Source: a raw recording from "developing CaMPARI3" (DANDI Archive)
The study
CaMPARI is a fluorescent calcium sensor that violet light converts permanently from green to red while calcium is high. Its fluorescence also dims reversibly on binding calcium. The authors expressed CaMPARI1 and candidate variants in mice with viral vectors and compared them by two-photon imaging of the living visual cortex.

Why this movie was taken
It is one of many recordings made to compare variants. Mouse phpV7-7 (P60) received CaMPARI1 variant 7 by retro-orbital injection of a PHP.N-capsid virus. Imaging was at 950 nm, 130 µm deep by the recording's name, during visual stimulation whose type and timing are not stored. Left: fluorescence, where active neurons should darken. Right: the same area, with the fall below each pixel's 85th percentile in the clip, in noise units from 1 (black) to 10 (white), so a calcium rise should light up. Clip 0 to 59.6 s, 150 frames, 0.4 s apart, each averaging 12 raw frames; smoothed in time and space. It is a 172x172 px crop of a 512x512 field, with place and time chosen using the authors' traces, so not a random sample. Flickering mottle is noise; tissue movement, bleaching, stray light or vessel shadows can also show. Motion and bleaching were not corrected. Scale not recorded; orientation may be rotated or mirrored.

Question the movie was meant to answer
Does the fluorescence of this variant change during visual stimulation, and if so where, when and for how long?

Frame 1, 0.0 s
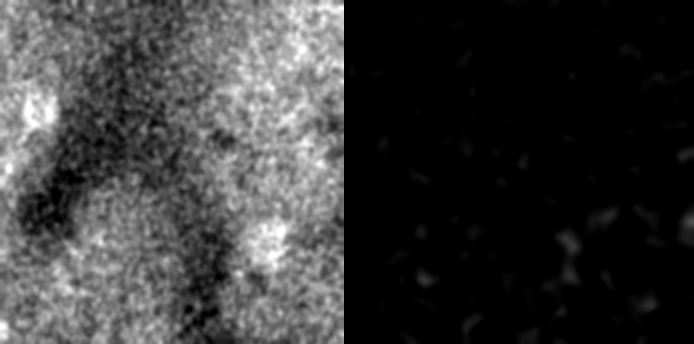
Near the top of layer 2/3, at about 130 µm, this patch of visual cortex contains neuronal cell bodies embedded in neuropil, the felt of axons, dendrites and synapses. Two bright somata express enough CaMPARI1 variant 7 to stand out from it, one on each side of a dark, forked band. The upper one is a ring with a dimmer centre, as expected if the sensor fills the cytoplasm and is largely kept out of the nucleus. The forked band is probably a branching blood vessel, either in the plane or shadowing it from above, since plasma carries no sensor and blood absorbs light.

When visual input makes a neuron fire, calcium enters through voltage-gated channels and is then pumped out or buffered. Calcium binding dims CaMPARI reversibly, so a spike burst should darken a soma, then let it recover as calcium is cleared. The experiment asks whether this variant reports such bursts in living cortex; the permanent conversion needs violet light, which is not mentioned for this recording.

At this moment both somata are bright and the fall map is nearly empty, so neither shows a strong calcium rise. Faint patches near the lower soma and at the tissue edge beyond it are too weak and scattered to separate from noise.

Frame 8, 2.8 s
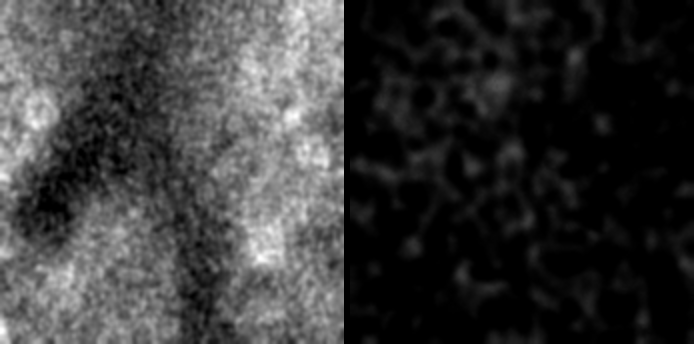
The upper soma begins to dim, but so does the tissue around the vessel, and no neuron shows a clear calcium rise. By 2.8 s the soma has lost about 8% of its starting brightness, the upper vessel band about 4%, and the neuropil and lower soma 2 to 3%. A weak calcium rise could add to the upper soma's larger loss, but the fall map shows no filled soma there. From about 2 s it shows only a weak, net-like haze over the upper vessel band and nearby neuropil.

Plasma should carry no sensor, so dimming that reaches the band points to a deeper or wider blood shadow, or to less glow from sensor above and below it. In other mice, GFP that cannot sense calcium also dims in visual cortex during gratings, an effect put down mainly to light absorbed by blood [PMC12119086]. Vessel dilation after neural activity takes a second or more and could act this way, though no dilation can be measured here.

A third, ring-shaped soma lies on the far side of the vessel from the upper soma, with a compact bright spot beside it. It grows clearer after the grainy first frame but its brightness holds steady, so nothing shows that it has moved into focus. Its steadiness also means that the dimming is not shared by all cells.

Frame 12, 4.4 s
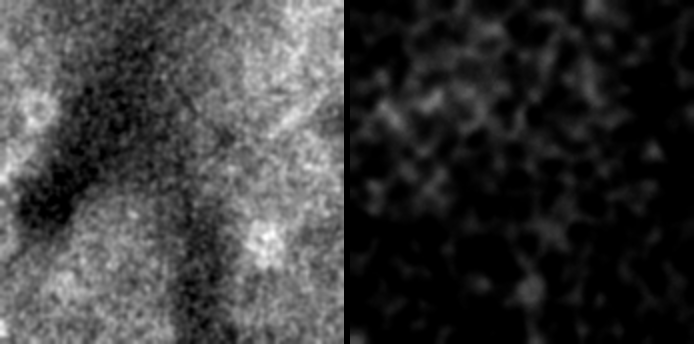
The loss centred on the vessel deepens a little, without a clear calcium rise in any neuron. The upper soma is now about 7% below its usual bright level, the upper vessel band about 3%, and the neuropil enclosed by the fork about 1%. The fall grows from about 3.2 s beside the vessel and over the vessel-facing side of the upper soma, crossing its edge instead of filling it.

A blood shadow fits a loss that is stronger over the vessel than in the neuropil farther away. It would hardly change how far the upper soma stands out from its own surroundings, however, and that contrast has also dropped by about a quarter. A weak calcium rise in this cell is therefore possible on top of the shadow. The lower and third somata stay within about 2% of their bright levels, so any such rise is not shared.

Across the vessel, a straight, slanting process, probably a dendrite lying in the plane, and a small dark hole, perhaps a capillary cut across, give landmarks. Both look different from frame to frame, but by no more than the graininess of the image would produce, so they do not show the cortex moving through the focal plane.

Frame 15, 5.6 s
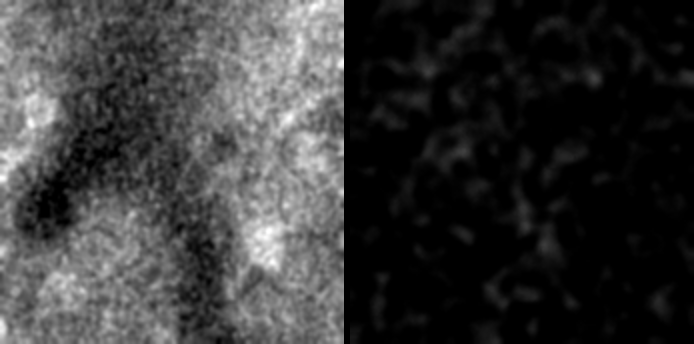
The weak fall is ending, and the tissue returns towards its bright baseline without any neuron having shown a clear calcium rise. The haze over the upper vessel band and nearby neuropil thins from 4.4 s and is nearly gone by 5.6 s. The band regains about 2%, while the upper soma rises from about 93% to 96% of its bright level and keeps its ring. The patch on its vessel-facing edge fades after about 5.2 s.

Calcium clearance could brighten the soma in a second or so, but the vessel band, which should hold little sensor, lightens at the same time. A lifting blood shadow explains the shared part of the recovery better. A small calcium fall in the upper soma could lie beneath it, since this cell lost more and regains more than its surroundings.

The lower soma brightens by only 1 to 2%. A thin process, possibly a dendrite, can be made out beneath it, and the slanting process and dark hole remain where they were.

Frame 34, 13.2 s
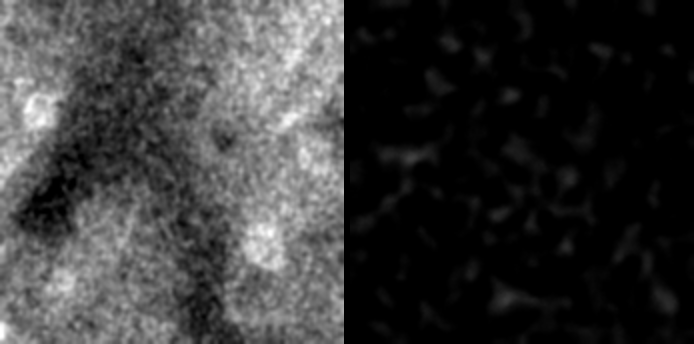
The neurons stay near their resting calcium level through this stretch, with no sustained visual response in any soma. The upper soma is back at its full brightness by about 7 s, slips to about 97.5% near 10 s and has recovered by 11.6 s. The fall map is almost empty at 6.8 to 8.0 s. A weak mottle returns around 9.6 s over the upper vessel band and nearby neuropil, then thins by 12.0 s. It fills neither bright soma: the upper one keeps its ring, and the lower one, though 2% or so dimmer, shows no matching fall. The faint patches at 13.2 s lie mainly along the vessel margins, where a changing blood shadow could make them. Brief bursts too weak to rise above the noise remain possible.

The slanting process and the dark hole, perhaps a capillary, keep the same strength on average, so the focal plane appears steady. Both somata return to about their earlier brightness, so bleaching or lasting loss of green sensor is not evident.

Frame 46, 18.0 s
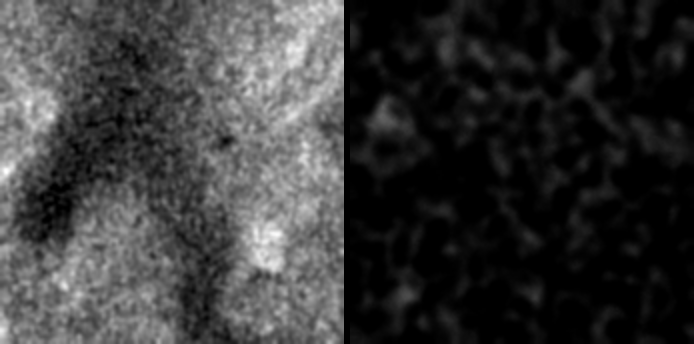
Several cell bodies dim slowly together, the first change here that is stronger in cells than in the tissue between them. From about 14 s the upper soma slides from its bright level to about 94% by 18.0 s, when a weak patch in the fall map covers much of it. The small pale body on the opposite side of the vessel's lower branch falls to about 95% and the third soma to about 96%. The neuropil enclosed by the fork loses about 1% and the upper vessel band about 2%.

Slow or repeated calcium entry, outpacing clearance, could dim the sensor this way, and shared input could make neighbouring neurons do so together. CaMPARI1 also releases calcium slowly [PMC6202339], which would smooth separate spikes into such a slide, if this variant behaves alike. A deepening blood shadow could explain the vessel's share, but would not pick out cell bodies.

Drift out of focus is less likely. The bright process below the upper soma, the slanting process and the dark hole all keep their contrast, whereas defocus should fade such fine structures. The lower soma ends as bright as it began, so any response leaves out at least one cell.

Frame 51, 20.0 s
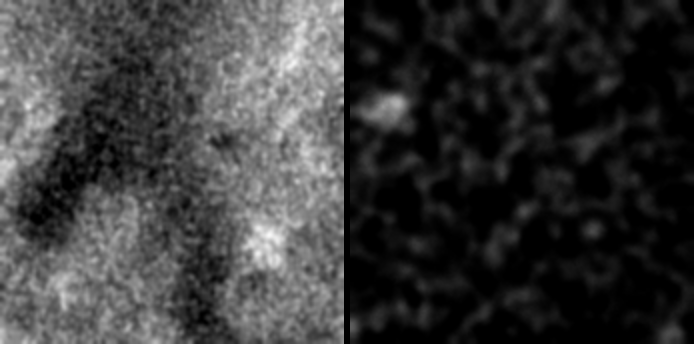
The upper soma gives the clearest candidate calcium rise so far. Its earlier slide pauses, with the soma regaining only about 1.5% at 18.4 to 18.8 s while the fall patch shrinks to an arc. From 19.6 s it fades again, and by 20.0 s it is down to about 91% of its bright level. A compact fall now covers most of its body, well above the surrounding mottle. Calcium entering during a spike burst could dim the whole cytoplasm within this roughly 0.8 s.

A bright body cut by the edge of the patch, beyond the small pale one, also falls to about 91%, so the upper soma may not be acting alone. The third soma and the small body hold at about 97%, and the lower soma at 98%, no lower than the tissue around it.

The slanting process and the lower soma keep their contrast through these frames, so a shift of focus is not needed. With the neuropil only 1 to 2% down, a blood shadow would not single out these two bodies.

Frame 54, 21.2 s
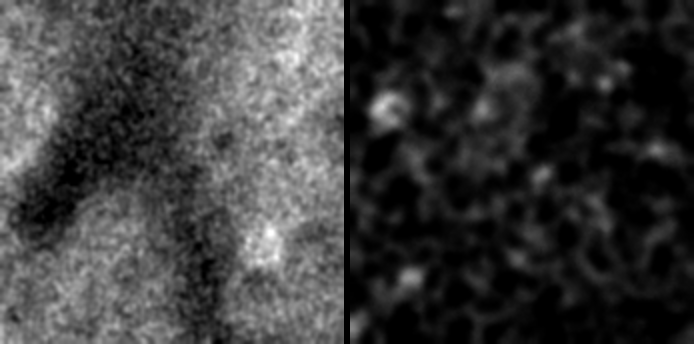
The upper soma stays dimmed at about 90%, and other cells now join it, which makes shared activity more likely than a fault in one cell's image. Its fall remains compact through 20.8 s, then opens into a broken ring by 21.2 s. That is the pattern expected when sensor-rich cytoplasm loses light around a sensor-poor nucleus. The bright body at the edge of the patch is down to about 88%.

The small body across the vessel's lower branch drops from about 97% to 92% and gains its own patch of fall, and the third soma slips to about 94%. Common synaptic drive could raise calcium in all of them within a second.

A weak haze returns along the upper vessel band as it dims by about 4% and the neuropil by 2%, so part of the change is shared with blood shadow or out-of-focus glow. That part is too small to explain the cells. The lower soma dims only about as much as the tissue around it and keeps its contrast, and the dark hole and lower branch show no matching displacement. Movement in depth is not excluded, but the landmarks do not show it.

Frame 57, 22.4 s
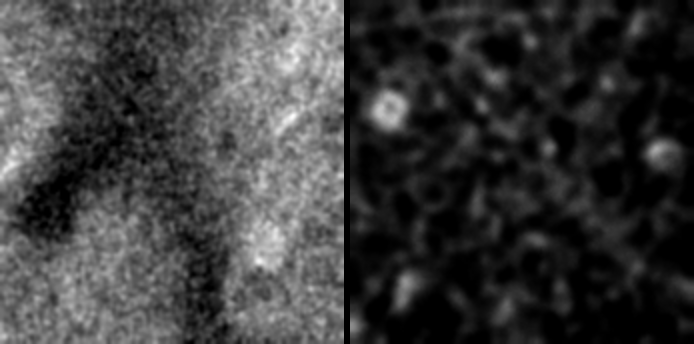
The upper soma now makes a strong case for a real calcium rise, because at least three other cell bodies reach their lowest brightness with it at 22.0 s. Its broken ring closes into a complete, soma-sized ring of fall with a weaker centre, and it is about 12% below its bright level. The bright body at the patch edge is also down about 12%, and the small body across the vessel's lower branch about 9%. The rounded fall beyond the slanting process lies on the third soma, which is down about 9% as well. Drifting gratings make CaMPARI1 neurons in visual cortex dim by a similar amount, with a median peak of about 10% [PMC9871923].

The upper soma has been dim for over 2 s. Repeated spiking could hold calcium up this long, and slow release of calcium by the sensor could prolong the dimming.

Neuropil and vessel dim by only 2 to 4%, and no structure brightens as these cells darken. A slight sideways movement may occur, but would brighten one edge of a cell while darkening the other, not darken a whole ring. The slanting process keeps its contrast although a thin process should suffer first from defocus. The lower soma falls by under 5%, little more than its surroundings.

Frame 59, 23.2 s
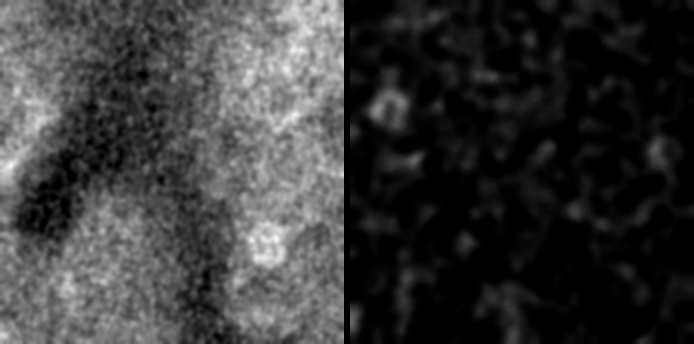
The upper soma, the third soma, the small body and the bright body at the patch edge recover together, as expected if spiking slows and pumps clear calcium faster than it enters. Within 0.8 s the upper soma rises from about 88% to 92%, the third soma from 91% to 94%, and the small body from 92% to 96%. The upper soma's fall weakens but remains a ring around a dimmer centre, so its cytoplasm is still partly dimmed about 3.6 s after the compact fall began. The third soma's rounded fall shrinks to a faint crescent, and that of the small body thins to a streak.

Neuropil and vessel regain about 1.5% over the same frames, so part of the recovery is shared by the tissue. A lifting blood shadow, or falling calcium in neuropil above and below the plane, could supply it. The cells regain two to three times as much, so a tissue-wide change alone is not enough.

The lower soma brightens only with its surroundings. The common timing among the other cells fits shared drive, but without a record of the stimulus it cannot be called visual.

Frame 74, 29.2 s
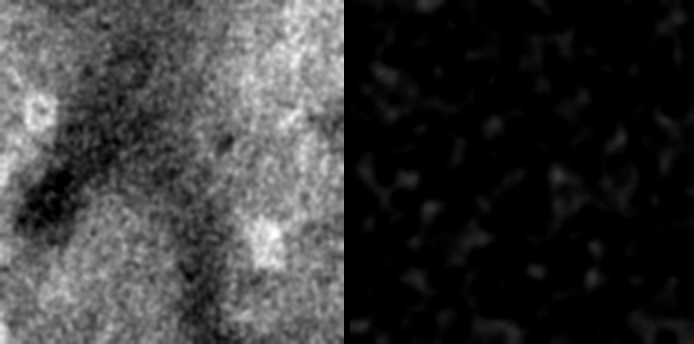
The upper soma partly recovers, dims a second time and then returns almost to bright, as repeated spike bursts with calcium clearance between them would produce. It reaches about 95% at 24.4 s, when its fall is a faint arc, and falls to about 89% at 26.0 s, 4 s after the first trough. A strong ring of fall accompanies this second trough and is still clear at 26.4 s. The soma recovers to about 93% by 27.2 s and 97% by 29.2 s, when its ring is bright and crisp. A reversible loss argues against bleaching or permanent conversion.

The third soma follows the same course more weakly, rising to about 99% at 24.4 s, dropping to 95% near 25.6 s and recovering to about 97%. The small body and the bright body at the patch edge dip again too, to about 94% and 92%. Neuropil and vessel fall only 1 to 3%, with the lower soma close to them at 97%. Shared activity that these cells join to different degrees would fit.

The slanting process and the dark hole keep their contrast through the second dip, so the landmarks give no sign that the focus shifted to cause it.

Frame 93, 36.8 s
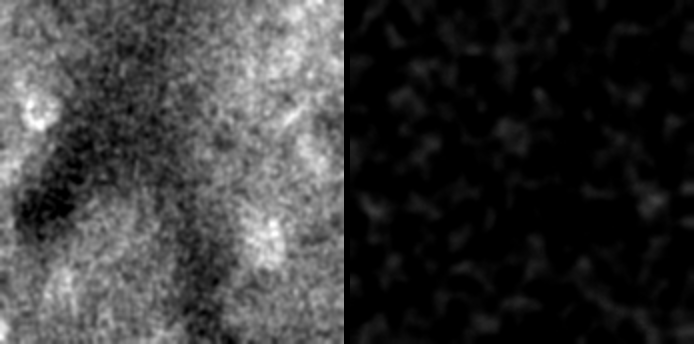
The neurons rest through these 7.6 s, with no sign of a sustained visual response, and the upper soma's repeated dips do not continue. Its cytoplasm stays bright around a dimmer centre, averaging about 99% of its usual bright level, as expected if calcium remains near rest. The third soma and the small body are back to 97 to 99%, and the third soma's ring can be seen again at 35.6 s. The lower soma also stays bright. The fall map holds only scattered mottle, almost vanishing at 32.8 s; its weak return by 36.8 s spreads across tissue and vessel and fills no cell.

The slanting process and the dark hole have the same contrast here as while the upper soma was dim between about 20 and 28 s. The focal plane therefore looks the same in both periods, which favours calcium over movement as the cause of those dips.

The regained brightness of all these cells also gives no sign of lasting sensor loss.

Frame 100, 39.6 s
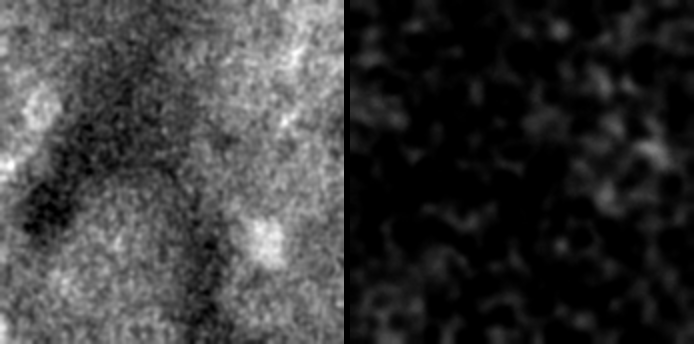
The third soma dims quickly, together with the neuropil beyond the vessel and, less strongly, several other cells. The fall map almost empties by 38.4 s, then from 38.8 s a patchy net builds around the slanting process. Its strongest spot, at 39.6 s, lies on the side of the third soma facing that process, and the soma has dropped from about 100% to 93% in little more than a second. Calcium entering during a spike burst could do this, and synaptic input raising calcium in many fine dendrites and axons could dim the neuropil around it by the observed 3%.

The upper soma falls to about 95%, the bright body at the patch edge from nearly 103% to 95%, and the small body to 96%. These neurons therefore begin to dim together again, while the lower soma loses only about 2%. The upper vessel band also darkens by about 2%, so a blood shadow or a change in out-of-focus glow contributes.

The slanting process and the dark hole keep their contrast, so nothing shows the cortex moving in depth.

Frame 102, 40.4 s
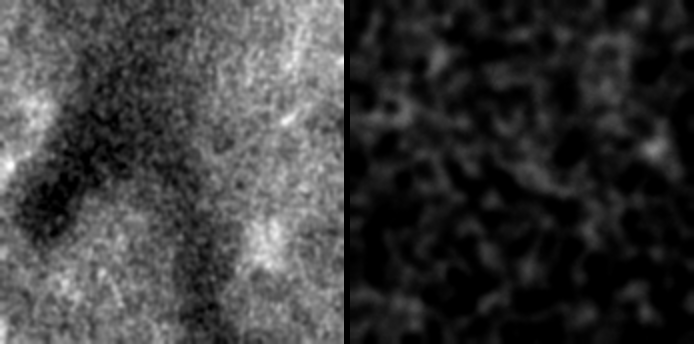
The dimming reaches its lowest point and spreads through the tissue, with the third soma, the upper soma and the bright body at the patch edge all near 93%. By 40.4 s a weak net covers the upper vessel band as well as the neuropil, including a streak along the vessel fork. Plasma should hold no sensor, so this part of the loss, 2 to 4%, is better explained by blood shadow or less glow from above and below than by synaptic calcium in the plane. Dilation remains possible.

The cells lose more than that. The strongest spot stays on the edge of the third soma through all three frames, smaller than the whole cell, while a small ring of fall forms towards the vessel-facing side of the upper soma. Partial patterns like these are less convincing than a complete ring, but weak calcium rises in both cells could produce them. The lower soma dims about as much as the tissue and keeps most of its contrast.

A faint, elongated outline in the neuropil at 40.4 s is too weak and recent to call a response.

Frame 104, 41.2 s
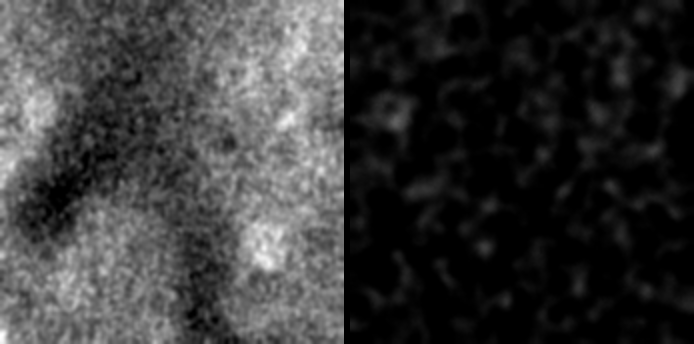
The tissue's weak dimming is ending, but the upper soma does not recover with it. Within 0.8 s the upper vessel band regains about 1.5% and the neuropil about 1%, and the streak along the fork disappears, as a lifting blood shadow or returning out-of-focus glow would produce. The third soma climbs from about 93% to 97% as the spot on its edge fades to a trace, recovering more than the tissue around it; calcium clearance could do this in such a time.

The upper soma stays near 94% and keeps a small patch of fall on its vessel-facing side after the surrounding net fades. Lingering calcium, or calcium still bound to the sensor, explains this better than a shadow, which should have lifted from the soma and the nearby vessel together. The rise is weaker than a complete ring of fall would show, so it remains only a candidate.

The elongated outline in the neuropil lasts through 40.8 s, then breaks into small patches. No matching bright cell body lies there, so a neuronal calcium rise is poorly supported. The lower soma brightens by about 1%, with the tissue.

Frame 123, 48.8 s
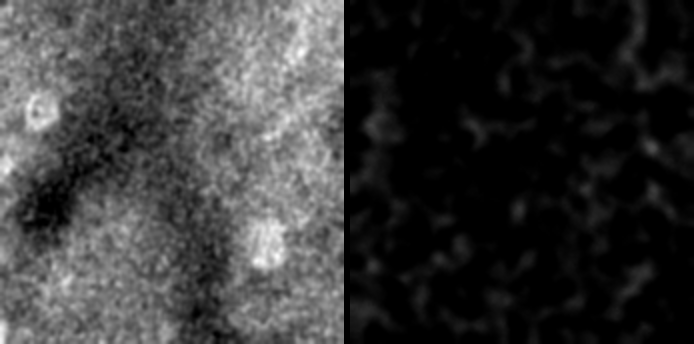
The upper soma recovers, dims again for about 2 s and then brightens once more, a weaker echo of its earlier dips that the other cells mostly do not share. It stays near 94% until 42.0 s, reaches about 98% at 43.2 s, falls to 92% at 46.0 to 46.8 s and is back at 97%, with a crisp ring, by 48.8 s. During the dip, two small spots of fall lie on opposite sides of its rim, with little between them. Calcium dimming the cytoplasm around a sensor-poor nucleus could leave such a pattern.

The fall map's mottle also strengthens over neuropil and vessel at 46.4 s, but these dim by only about 2%, and the third soma and the small body are no lower than about 96%. The lower soma loses 2 to 3% while keeping its contrast. A blood shadow can supply the common part, not the extra loss in one cell.

The slanting process and the dark hole are as strong during the dip as before it, so a slip out of focus is not supported. A calcium rise largely confined to this neuron is the better reading, though still unproven. The recovery again argues against bleaching.

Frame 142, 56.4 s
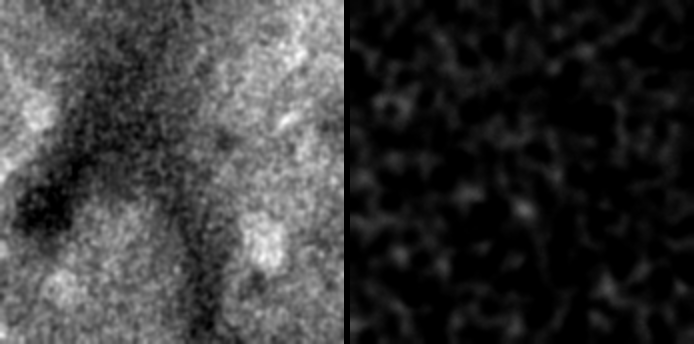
The upper soma makes another shallow dip, returns to full brightness and begins to dim again, while no neuron shows a sustained visual response. Near 50 s it is down to about 94%. A weak fall spreads over the upper vessel band and the neuropil beyond it at the same time, and these lose 1 to 2%. Because plasma should carry no sensor, a passing blood shadow explains this shared loss better than synaptic calcium in the plane. The upper soma's extra few percent could be a small calcium rise, but its fall does not form a clear ring.

The fall map is almost empty by 54.0 s, and the upper soma reaches its full bright level at 54.4 to 54.8 s. By 56.4 s it is back to about 95% under a faint, ring-like fall no stronger than the returning mottle.

The lower soma stays bright without a matching fall, and the slanting process and dark hole keep their contrast, so a change of depth is not evident. That the upper soma can still regain its full brightness this late gives no sign of marked bleaching or lasting sensor loss.

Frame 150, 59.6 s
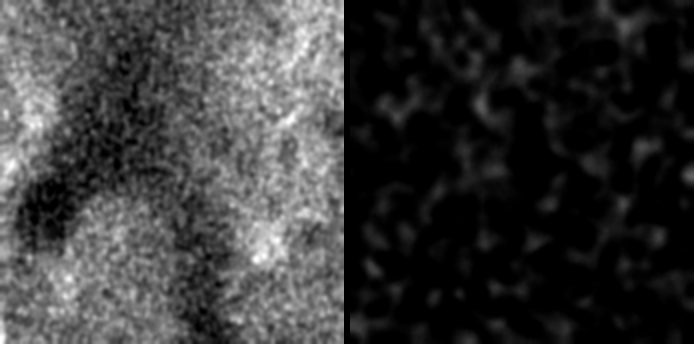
The upper soma gives one last weak dip, too poorly shaped to call a visual response. It stays near 94% from 57.6 to 58.8 s and rises to about 95% by 59.6 s. At 57.6 s its cytoplasm has faded beneath a wedge of fall that runs past the cell along the vessel margin. The wedge contracts to a patch over the soma by 58.4 s, leaving only fragments by 59.6 s. A small calcium rise could dim the soma, but would not readily darken tissue beyond it, so a change at the vessel margin probably contributes.

The bright body at the patch edge is also several percent down, while the third soma and the small body stay at about 97 and 99%. The lower soma keeps most of its brightness without a matching fall. Its ragged outline and the small ring-like shape beside the slanting process at 59.6 s come from a single, grainier frame and need not mean movement.

Across the clip, the upper soma's dips at about 22 and 26 s remain the best candidates for calcium. Three other cell bodies dipped with them and fine landmarks kept their contrast. Without stimulus times, none can be tied to vision.

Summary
Neurons in upper layer 2/3 of visual cortex express CaMPARI1 variant 7 beside a forked dark band, probably a blood vessel or its shadow. Firing admits calcium, which binds the sensor and dims it; as pumps clear the calcium, fluorescence should recover.

The upper soma dims weakly around 4 s, mainly with the tissue beside the vessel. From about 14 s it, a third soma across the vessel and a small pale body slide down by 4 to 6%. From 19.6 s the upper soma falls further, and at 22.0 s it is about 12% below its bright level, as a complete ring of fall. A bright body at the patch edge is down about 12%, the third soma and the small body about 9%, and neuropil and vessel 2 to 4%. All recover partly by 24.4 s, dip again near 26 s and are close to bright by about 30 s. After a rest to about 38 s, the third and upper somata fall to about 93% near 40 s; the third recovers with the tissue, the upper a second or more later. The upper soma dips alone at about 46 s, and weakly near 50 and 57 to 59 s. The lower soma shows little beyond the change in its surroundings.

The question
Yes in part: fluorescence changes reversibly in cell bodies, in a way that fits calcium, but a response to vision is not shown. The best case is the upper soma from 19.6 s to about 29 s, with troughs at 22 and 26 s, joined by three other bodies. Its size matches the median peak of about 10% reported for CaMPARI1 neurons during gratings [PMC9871923]. A thin process and a dark hole keep their contrast, no structure brightens as the cells dim, and the losses follow the cells' outlines, so a change of focus is less likely than calcium. Somata change rather little when displaced a few micrometres in depth, unlike much smaller structures [PMC7318612]. Movement is not excluded, because depth was not recorded. Without stimulus times, nothing can be tied to vision.

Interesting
1. Four cell bodies dim and recover together at 22 and 26 s. Shared synaptic drive, visual or spontaneous, could do this; a common change in the tissue could add to it. I am fairly sure of the shared timing, moderately of calcium as its main cause. Stimulus times, repeated trials and a calcium-insensitive red marker would test it.

2. The bright lower soma hardly takes part. It may be less active, prefer another stimulus, be another cell type, or hold so much sensor that calcium is buffered. Confidence in any one of these is low. Showing many stimulus directions and comparing response with sensor level across many cells would help.

3. Neuropil and vessel band dim and recover together by a few percent, notably around 4, 22 and 40 s. Light absorbed by blood is a good candidate, since calcium-insensitive GFP also dims in visual cortex during gratings [PMC12119086]. Less glow from calcium-bound sensor out of the plane could contribute. I am fairly sure of the shared change, not of its cause. A plasma dye in a separate channel and a sensor-free fluorophore would separate these.

